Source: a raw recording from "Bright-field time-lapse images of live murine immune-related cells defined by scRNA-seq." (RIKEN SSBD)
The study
The depositors filmed single live mouse cells in bright field, then isolated each with an automated cell picker and profiled it by single-cell RNA sequencing, which assigned its type. One set covers three cell lines (T cell, leukemia, hematopoietic progenitor); the other covers primary peripheral blood mononuclear cells (CD4+ T, CD8+ T and B cells).

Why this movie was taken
It is one of many in the blood-cell set, collected so that each cell's images are paired with a sequencing-defined type. It was not chosen for any event. The cell is a primary CD4+ T cell. No treatment, stimulus or control is recorded; medium, temperature and substrate are unknown. Images are greyscale transmitted light, one focal plane, Nikon Ti2-E, 20x objective, with no fluorescent marker; brightness is optical contrast and depends on focus. There are 30 frames, 1 min apart, 0 to 29 min, in one 32 x 32 µm panel, enlarged 4x to 0.08 µm per pixel (original 0.32 µm), with fixed contrast. The crop appears re-centred on the cell (inferred), so travel cannot be measured and other objects may shift because the crop moves. Any other cell in view is of unknown type.

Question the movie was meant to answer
What do the shape, outline and internal texture of this cell look like over about half an hour, and do they change?

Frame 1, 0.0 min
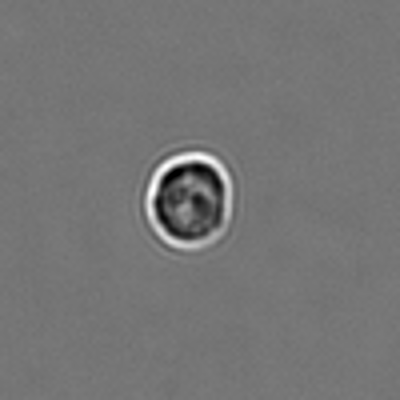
This CD4+ T cell is a circulating mouse lymphocyte. In general, such a cell is mostly nucleus, with dense chromatin clumped against the nuclear envelope and only a thin shell of cytoplasm holding a few mitochondria, the centrosome and a small Golgi. An actin cortex under the folded, microvillus-bearing membrane keeps a quiescent cell compact. Chemokine or antigen-receptor signals can reorganise that cortex within minutes, producing a leading edge and a trailing uropod, while growth into a blast takes many hours. No stimulus is recorded here, so half an hour of filming mainly tests whether the cell stays round or spontaneously polarises, blebs or reshapes, and whether its contents shift.

The cell now looks intact and unpolarised. Its body is roughly 6–7 µm across, which fits a small, non-blast lymphocyte, and its smooth, continuous margin carries no lamellipodium, uropod or blebs. The cell is not a perfect sphere: it is slightly elongated, with one flank flattened and a faint angle at its lower end, perhaps from uneven cortical tension or weak contact with the substrate. The mottled interior probably combines clumped chromatin with overlying organelles, but without a marker the nuclear boundary cannot be identified, and a single frame cannot establish quiescence or viability.

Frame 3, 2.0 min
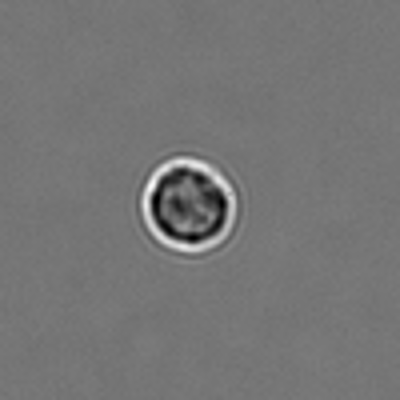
The T cell keeps its compact, unpolarised form but is not static: its outline and contents both change from minute to minute. The flattened flank seen at the start has filled out by 1 min, when the cell is almost circular. The body is then about 0.4 µm wider and 0.2 µm shorter with the same projected area, so it has rounded up and not spread. By 2 min it is a slightly slanted oval, with a flat stretch on the upper right ending in a slight corner. No protrusion grows from the corner, so it is not a leading edge.

The interior is also redistributed, with dense patches in a different arrangement each minute. Chromatin clumps in an interphase nucleus generally hold their relative positions over such times, so the whole cell or its nucleus has probably turned, presenting a new face. A tiny speck on the right margin, perhaps a small projection or attached particle, sits in the same place at 1 and 2 min. If it is one object, the cell did not simply spin in the image plane; turning about another axis, or a nucleus turning under a steadier surface, fits better. Small fluctuations in actomyosin cortical tension could reshape the margin too, and a focus shift could alter the texture; these frames cannot separate them.

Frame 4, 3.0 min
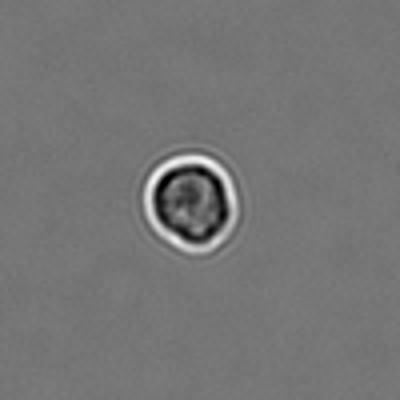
The T cell has deformed slightly, pushing out a low, blunt bulge at its lower end while the rest of the body stays compact. The flat stretch and corner on the upper right have rounded out. The margin beside the new bulge is now straight to faintly indented, and the cell is marginally longer toward the bulge. The bulge is broad and keeps the same continuous dark rim as the rest of the cell, so it does not look like a classic bleb or a thin lamellipodium. One frame cannot show whether it will grow into a polarised front or rear.

The dense central patch now lies in the upper half, and a paler area fills the base of the bulge, perhaps cytoplasm or an organelle beside the nucleus. Rolling could have brought an existing bump into profile, but the indented shoulder would also fit local cortical contraction or weakening, with cytoplasm shifting into the bulge. Both may be happening.

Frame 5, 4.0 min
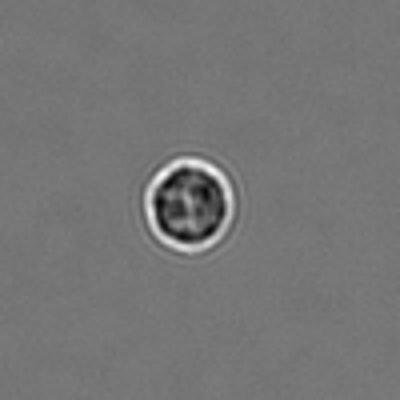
The T cell has lost its lower bulge within a minute and is nearly round again, so the bulge was not the start of a lasting front or uropod. The indented shoulder beside it has filled out to a smooth curve. The upper left flank is now flattened instead, meeting the top in a blunt corner. Either the cortex pulled the bulge back while tension shifted elsewhere, or the cell turned and carried it out of profile. In human naive T cells, cortical tension restores a round shape about 1–2 min after a large deformation (PMC10225623), so a recoil this quick needs no special signal. The outline is also about 8% smaller in area, losing some 0.25 µm in width as well as length. Loss of the bulge alone would not narrow the body, so cell height or focus has probably changed too.

The interior favours at least some turning: the single dense patch of the upper half has given way to separate patches on the left and upper right, divided by a paler streak. These could be clumped heterochromatin, which is prominent in mouse lymphocyte nuclei, but organelles above or below the nucleus would look similar. The dark margin is also thinner and more broken, so a focus change may contribute to the new texture.

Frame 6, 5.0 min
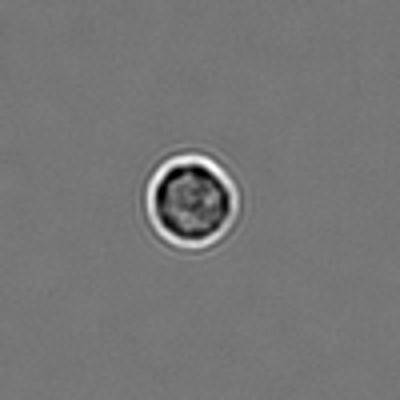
The T cell keeps reshaping slightly without committing to a polarity axis. Its upper left flank, flattened a minute ago, has rounded out, and the upper right is now straight, ending in a blunt corner on the right side. A flat stretch was also there at 2 min, but it disappeared in between, so this need not be the same patch of membrane. The body is about 0.2 µm wider than a minute ago and hardly changed in length, and nothing extends from the corner, which again fits either shifting cortical tension or an irregular, weakly attached cell turning.

The separate dense patches and the pale streak between them have been replaced by a milder central patch in a paler, more even interior. That is unlikely to be chromatin decondensing, which would be surprising in a minute without a stimulus. The dark margin has thickened and become more continuous at the same time, so a change in cell height or focus probably contributes, with or without further rotation.

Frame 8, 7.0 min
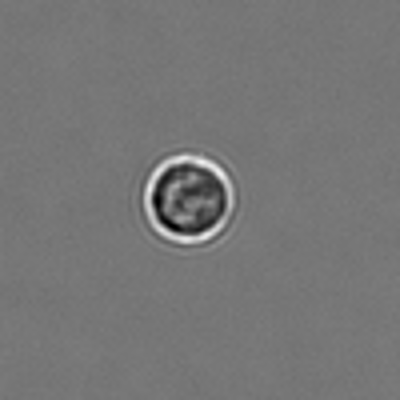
The T cell returns to an almost circular outline without having developed a front or rear. The blunt corner on its right side lasts through 6 min, when the upper left flank is also slightly flattened, and is gone by 7 min. A corner that lasts at least a minute but never lengthens fits a small local deformation of the cortex that relaxes, or a fixed irregularity turned out of profile, better than a growing protrusion. From 6 to 7 min the outline also shrinks by about 0.2 µm in both directions while its dark margin and halo weaken, which points to a change in cell height or focus and not to contraction along one axis.

The interior rearranges at each step: a pale oblique streak crosses the upper half at 6 min, and by 7 min a dense band lies right of centre with a pale arc curving around its left side. The return of coarse contrast so soon after the even texture at 5 min argues further against chromatin decondensing then. Reorientation of the cell or nucleus remains likely. The dark margin is now heaviest at the lower left and weaker on the right, perhaps from a tilt or uneven thickness.

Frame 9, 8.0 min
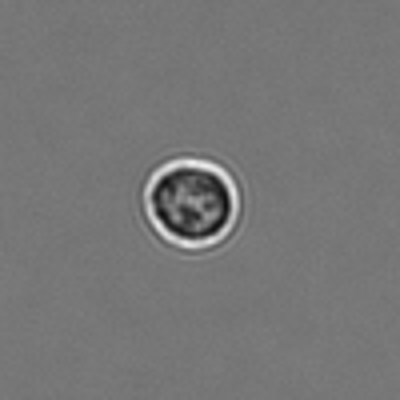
The T cell has gone from nearly round to slightly oval, widening from left to right by about 0.4 µm while its other dimension hardly changes. Its outline therefore grows by about 5% in area, but only back to its size at 6 min, and no thin sheet spreads from any side. A change in cell height or focus is a likelier source of the extra area than spreading. The lower left flank has straightened and meets the upper left flank in a blunt angle on the left, while the right side is broadly curved. Nothing thin or ruffled extends from that angle, so the elongation is not yet evidence of a front or uropod. Slightly uneven cortical tension could produce it, as could a mildly non-spherical cell turning its longer axis into view.

The interior is compatible with some turning: the dense band and pale arc are gone, replaced by a dense patch below centre and smaller ones at the right and upper left, around a paler middle. The dark margin is now more even, with the right side strengthened, which fits the earlier suggestion of tilt, though a focus change could contribute.

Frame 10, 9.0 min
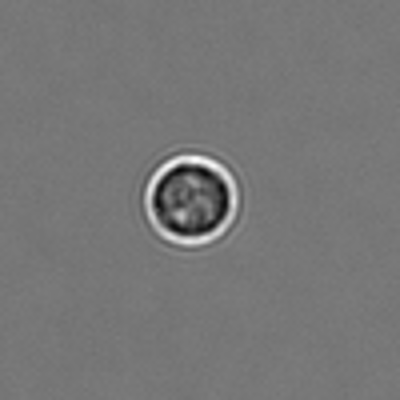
The T cell has lost its slight oval shape within a minute and is almost circular again, so the elongation at 8 min was not the start of polarisation. The blunt angle on the left has smoothed into the curve, and the body has narrowed from left to right by about 0.2 µm with almost no change in the other direction. A cortex under fairly even tension would round the cell up like this, but an irregular cell turning its longer axis out of view would look much the same.

The interior again favours some turning: the dense patch below centre has given way to milder patches, with a compact pale spot at the lower left and a pale streak near the top. The pale spot could be a cytoplasmic pocket or a gap between chromatin clumps. The dark margin is thicker around most of the cell but weak beside that spot, so tilt or a focus change probably contributes too.

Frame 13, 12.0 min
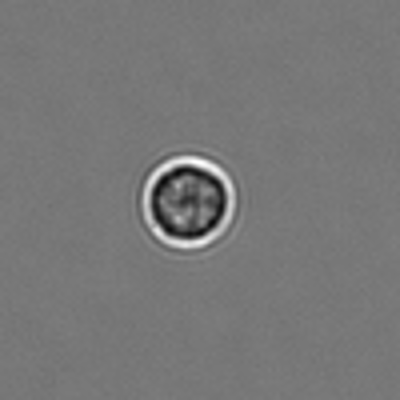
The T cell goes through another brief deformation and recovers without polarising. At 10 min its outline is angular, with a blunt bulge at the lower end beside an indented left shoulder, much like the shape at 3 min. By 11 min the shoulder has filled out, leaving a slightly narrow, elongated body with a mild point below. At 12 min the cell is nearly round, apart from a flat stretch on the upper right. The bulge's return in a similar form could mean that a lasting irregularity rotates in and out of profile, but repeated local contraction of the cortex would also fit.

The dense interior patch moves from the upper half at 10 min to a branched central patch at 12 min, with a different pattern between, again favouring turning. A tiny bright spot sits on the upper right margin at 10 min, and one appears at the lower left at 11 and 12 min. These may be small membrane projections or attached particles; if they are the same object, the cell has turned, but one-minute sampling cannot establish that.

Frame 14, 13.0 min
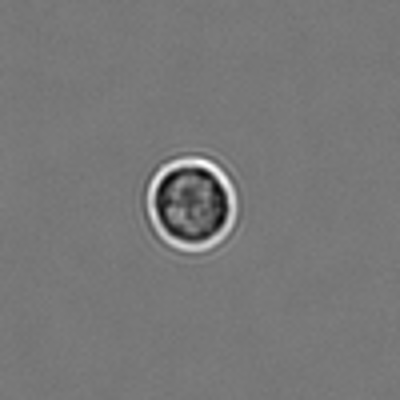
The T cell changes from nearly round to a faint, slanted oval without spreading: it narrows from left to right by about 0.2 µm and lengthens by no more than about 0.1 µm. The flat stretch on the upper right persists and now runs further down the right flank, with no corner growing out of it. A modest local rise in cortical tension could flatten that side, but a slightly irregular cell turning would look similar. The change is within the range of earlier deformations, so it is not evidence of polarisation.

The branched central patch has become a broader, softer dense patch above centre, with a pale area at the lower left, again compatible with partial turning. The tiny bright spot on the lower left margin, present at 11 and 12 min, is gone; a small projection may have retracted, or it or an attached particle may have turned out of profile or detached.

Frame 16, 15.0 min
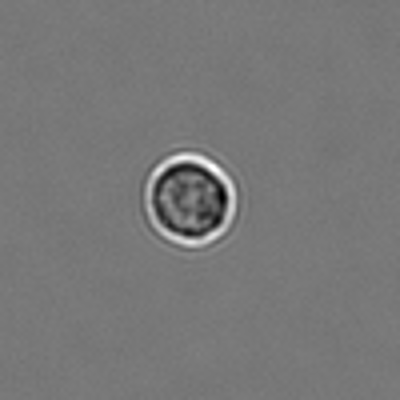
The T cell first rounds up, then becomes angular again, still without polarising. By 14 min the oval has relaxed to a nearly circular outline and the flat right flank has filled out, leaving only slight flattening at the lower left. At 15 min the upper right is flat again, ending in a blunt corner on the right, and a second low angle has formed at the lower end beside a straight to faintly indented margin. The body is no wider overall, so the cell is probably redistributing its shape under uneven cortical tension, or turning an irregular side into profile.

The central dense patch and lower-left pale area lie in roughly similar places at 13 and 14 min, but by 15 min the centre is paler and a dense patch lies at the lower right. Blurred patches this coarse can line up by chance, so the resemblance is only weak evidence that turning paused. The larger internal change coincides with the new corners, which fits rotation but would also fit deformation displacing the contents.

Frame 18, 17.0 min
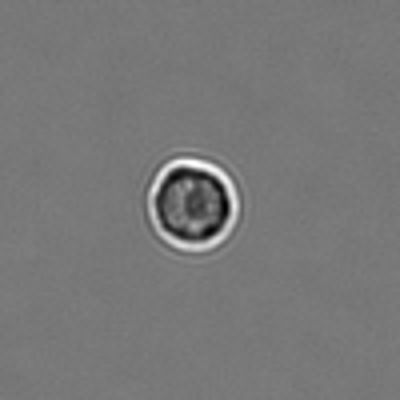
The T cell stretches and recoils within two minutes, still without holding a polarity axis. At 16 min it is a clear oval, about 0.5 µm longer from top to bottom and 0.3 µm narrower than at 15 min. The earlier corners have smoothed out, and a blunt angle has formed on its left flank. By 17 min it is nearly round, with a low shoulder at the upper left beside a flat to faintly indented stretch. Projected area hardly changes, so this is not spreading. Uneven cortical contraction could squeeze the body this way, as could turning of a non-spherical cell.

The angle and shoulder could be the same irregularity carried round, but the interior does not simply rotate with them in the image plane. Pale branching streaks at 16 min give way to a dense patch near the centre, between pale spots above and below. Tumbling out of the plane, or deformation with some turning, therefore fits better. The margin stays heaviest on the right throughout, possibly from persistent tilt.

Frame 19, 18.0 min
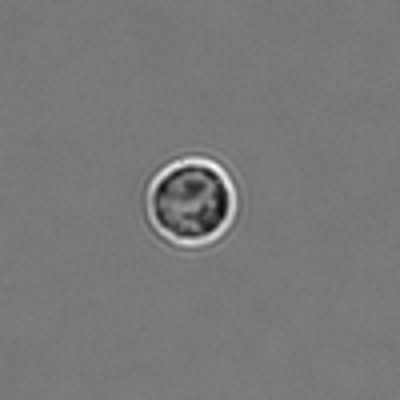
The T cell rounds up again: the low shoulder at its upper left and the flat to indented stretch beside it have smoothed into a nearly circular outline, so they were not an early front or uropod. The body is slightly shorter from top to bottom and about as wide, with only mild flattening left at the lower left. Cortical tension evening out would draw the shoulder back this way, though turning could also have carried it out of profile.

The contents again look rearranged. The dense patch near the centre has been replaced by a wedge-shaped one in the upper half, with a pale oblique band below it and another dense area at the lower right. The dark margin has thinned except on the right and the surrounding halo has weakened, so focus or cell height may have changed too. The persistently heavy right side says little about turning: the halo is also brightest toward that side, so uneven lighting could produce it as well as a lasting tilt. A tiny notch in the halo at the upper left could be a small projection or an attached particle.

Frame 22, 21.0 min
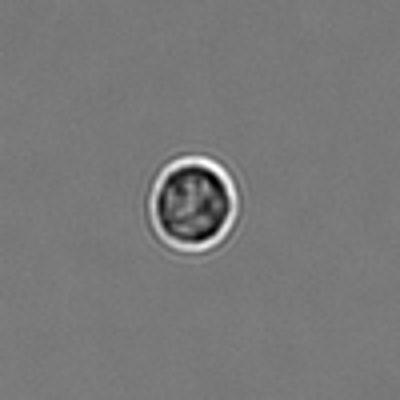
The T cell makes two more short-lived deformations, still with no lasting front or rear. At 19 min it lengthens slightly into a blunt angle at its lower end beside a straight lower left flank, and by 20 min that angle has rounded out. At 21 min it is mildly oval, a few tenths of a micrometre longer from top to bottom than at 18 min and slightly narrower, with a low corner on the right between two flatter stretches. Blunt angles have by now appeared on nearly every side of the cell. A single fixed contact or polarity axis would be expected to favour one side, so shifting cortical tension or tumbling fits better.

The contents change at each step: scattered small patches at 19 min give way to a pale arc above a dense patch near the lower end, then to patches at the upper left and right of centre. The heavy right margin shifts to the lower right at 20 min and the upper right at 21 min, which fits small changes in tilt under one-sided lighting. The notch at 18 min is gone by 19 min.

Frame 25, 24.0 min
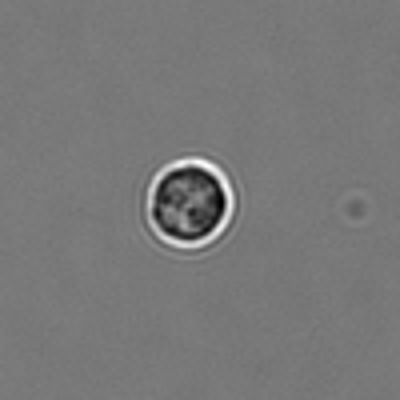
The T cell rounds up, deforms briefly and rounds up again, still without polarising. The oval shape and right-hand corner have relaxed by 22 min. At 23 min the lower left flank is straight and meets the lower end in a blunt angle, which has mostly smoothed out by 24 min. A small, sharper kink then stands on the left, beside a dark spot in the margin, with a milder corner on the right above a flatter flank. The body is now about 0.2 µm shorter from top to bottom than at 21 min and about as wide, so it has not spread. These angles again fit fluctuating cortical tension or an irregular side turning into profile.

The contents change strongly at first, from fine mottling at 22 min to coarse patches at 23 min. At both 23 and 24 min a pale oblique zone separates two dense regions, and a dark spot lies on the lower left margin. The cell may have turned less in that minute, but the patterns overlay only loosely, so this is a weak sign. The faint, out-of-focus object nearby is unidentified and does not touch the cell.

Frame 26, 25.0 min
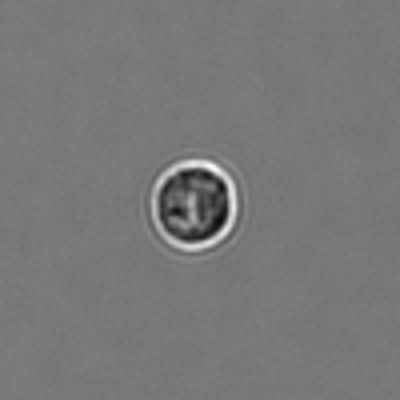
The T cell deforms slightly again without polarising. It narrows by about 0.25 µm from left to right while its length stays the same. The kink on its left is gone, and the mild corner on its right gives way to a straighter flank. A flat to faintly indented stretch now lies at the upper right, between two low shoulders. Nothing extends from either shoulder, so this fits a small local pull by the actomyosin cortex, or an irregular side turned into profile, better than an early front.

The contents rearrange again. The pale oblique zone is replaced by a nearly upright pale bar near the centre with shorter ones at the upper right and lower left, beside a compact dense patch on the left. These bars could be gaps between chromatin clumps or cytoplasm over the nucleus. If the upright bar is the former oblique zone, it turned counterclockwise, whereas the heaviest margin moved clockwise to the lower right. Simple rotation in the image plane is therefore unlikely; tumbling out of plane or a changed tilt fits better.

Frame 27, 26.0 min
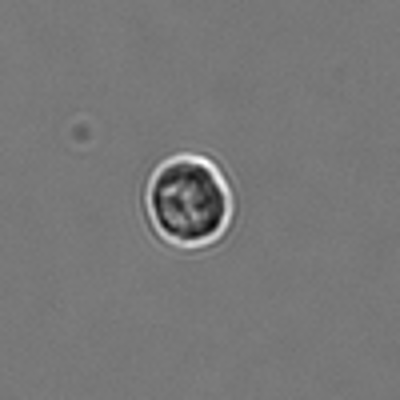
The T cell deepens the deformation it began a minute ago, still without forming a front or rear. The flat stretch at its upper right has lengthened down the right flank and now ends in a low, blunt corner, while the lower left flank has also straightened. The body is about 0.2–0.3 µm longer from top to bottom and hardly wider, making a slightly slanted oval. Nothing thin or ruffled extends from either end, so uneven cortical tension remains a reasonable explanation.

The contents change again, though less obviously. A dense patch left of centre with a pale area below it, and the heavy margin at the lower right, lie in roughly the same positions. The upright pale bar, however, has given way to a more broken, branching pale zone, with a new short pale streak at the upper left. This partial resemblance would fit local cortical deformation with little rolling, but coarse patches can match by chance, so it does not favour one cause over the other.

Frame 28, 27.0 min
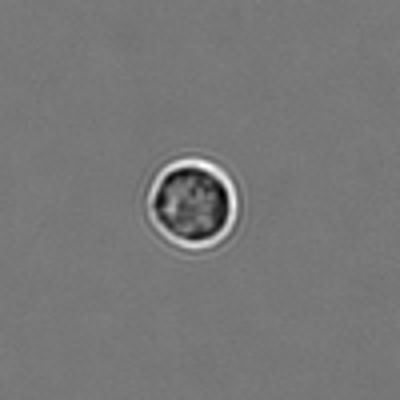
The T cell recoils from its slanted oval toward a rounder outline within a minute, so the deformation that built up from 25 to 26 min was also not the start of polarisation. It shortens by roughly 0.2–0.3 µm from top to bottom and widens by about 0.3 µm, with little change in area, and the flat right flank and its low corner fill out. This exchange of length for width fits cortical tension evening out rather than spreading. The recoil is incomplete: a blunt angle has sharpened on the left, above a still fairly straight lower left flank, leaving a mild oblique oval.

The contents rearrange again: the dense patch left of centre and the branching pale zone give way to finer, milder mottling, with a pale spot just inside the left angle. The heavy margin now lies on the right, with a second dark stretch on the left. Shape and contents change together in this minute, which turning would explain, perhaps with a focus change, but a deformation that displaces the contents would also fit.

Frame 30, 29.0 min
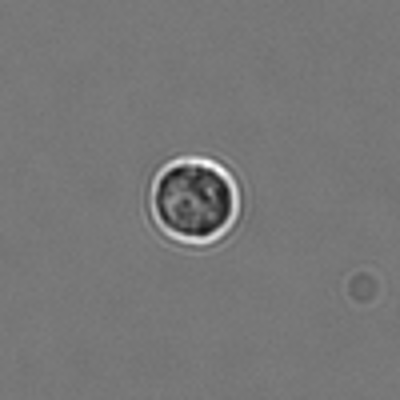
The T cell goes through one more stretch and recoil, and ends the half hour compact and without a front or rear. At 28 min the blunt left angle has smoothed out, and the body is about 0.3 µm longer from top to bottom and 0.3 µm narrower, with a small kink on the right above a straight lower right flank. By 29 min the kink is gone, but the cell has not simply rounded up: it is about 0.5 µm shorter from top to bottom and 0.3 µm wider, a mild oval lying across its previous long axis, with a low angle at the lower end and a flattened top where the dark margin is briefly broken. A swing from one axis to the other shows that no axis persists. Uneven cortical tension fits this, as does an irregular cell turning.

The contents again change at each step: a branching pale centre with a pale lower left patch gives way to an oblique dense band at the upper right and a small dark spot left of centre. Over the whole movie, fluctuating tension combined with tumbling is my best guess. The cell never sustains a front, uropod or growth, which fits a resting lymphocyte but does not prove quiescence.

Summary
This CD4+ T cell stays a small, compact lymphocyte for 29 minutes, while its outline fluctuates continually. In general, an actin cortex under tension keeps a resting T cell round, and a large nucleus with clumped chromatin fills most of it. Signals can break that symmetry within minutes to make a leading edge and a uropod. Here, flattened sides, low bulges and blunt angles appear and usually relax within one or two minutes. A lower bulge appears at 3 min, is gone by 4 min, and returns in similar form at 10 min. The cell is visibly oval at 0, 2–3, 8, 16, 21, 26–27 and 29 min, at most about 15% longer than wide, with its long axis in different directions. Its length changes by up to about half a micrometre in a minute. Its internal pattern is lost from one frame to the next. Fluctuating cortical tension combined with tumbling of a weakly attached cell is my best guess. Focus changes may contribute to the texture and to small changes in apparent size.

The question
The movie answers the outline part clearly: the cell is a nearly round to slightly oval body about 6–7 µm across, with a mostly smooth margin. It changes shape slightly and reversibly, as at 3–4, 7–9 and 15–17 min, with no sustained polarity, spreading, growth or clear blebbing. A B cell filmed in the same way put out visible protrusions, so protrusions that large would have been seen, although very fine ones could hide in the halo. Projected area varies by up to 8% between frames and drifts down by about 3–5%. The halo weakens over the same period, so slow focus drift or slight shrinkage could explain the decline; the movie cannot say which.

It answers the texture part only partly. The interior is mottled with dense and pale patches that rearrange every minute. Without a nuclear marker or focal series, these frames cannot separate chromatin from organelles, or internal movement from rotation and focus. They also cannot establish quiescence or viability.

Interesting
1. The blunt angles have no preferred place: the sharpest one points in a different direction from frame to frame, all round the cell. This argues against one fixed contact or a hidden polarity axis. Confidence is moderate. Filming on adhesive and non-adhesive surfaces, with contact imaging and a sparse surface label, would test this.

2. The contents lose their arrangement within a minute: neighbouring frames resemble each other no more than frames many minutes apart, even when any turn in the image plane is allowed for. Resemblances at 13–14, 23–24 and 25–26 min are within chance. Another CD4+ T cell and a B cell in this set behave much the same way. Tumbling out of the plane, nuclear rotation and focus change are all possible. Confidence is high in the loss of pattern, low about the cause. Fast three-dimensional imaging of DNA and membrane labels could separate them.

3. The cell repeatedly exchanges length for width and recoils (16–17, 26–27 and 28–29 min). Human naive T cells round up in about 1–2 min after being expelled from a micropipette (PMC10225623), so ordinary cortical tension is fast enough for the recoil; what starts each stretch is unknown. A tumbling non-spherical cell would look similar. Confidence is low. Three-dimensional shape measurements with and without myosin II inhibition would help, sampled every few seconds because one-minute intervals may miss faster dynamics.

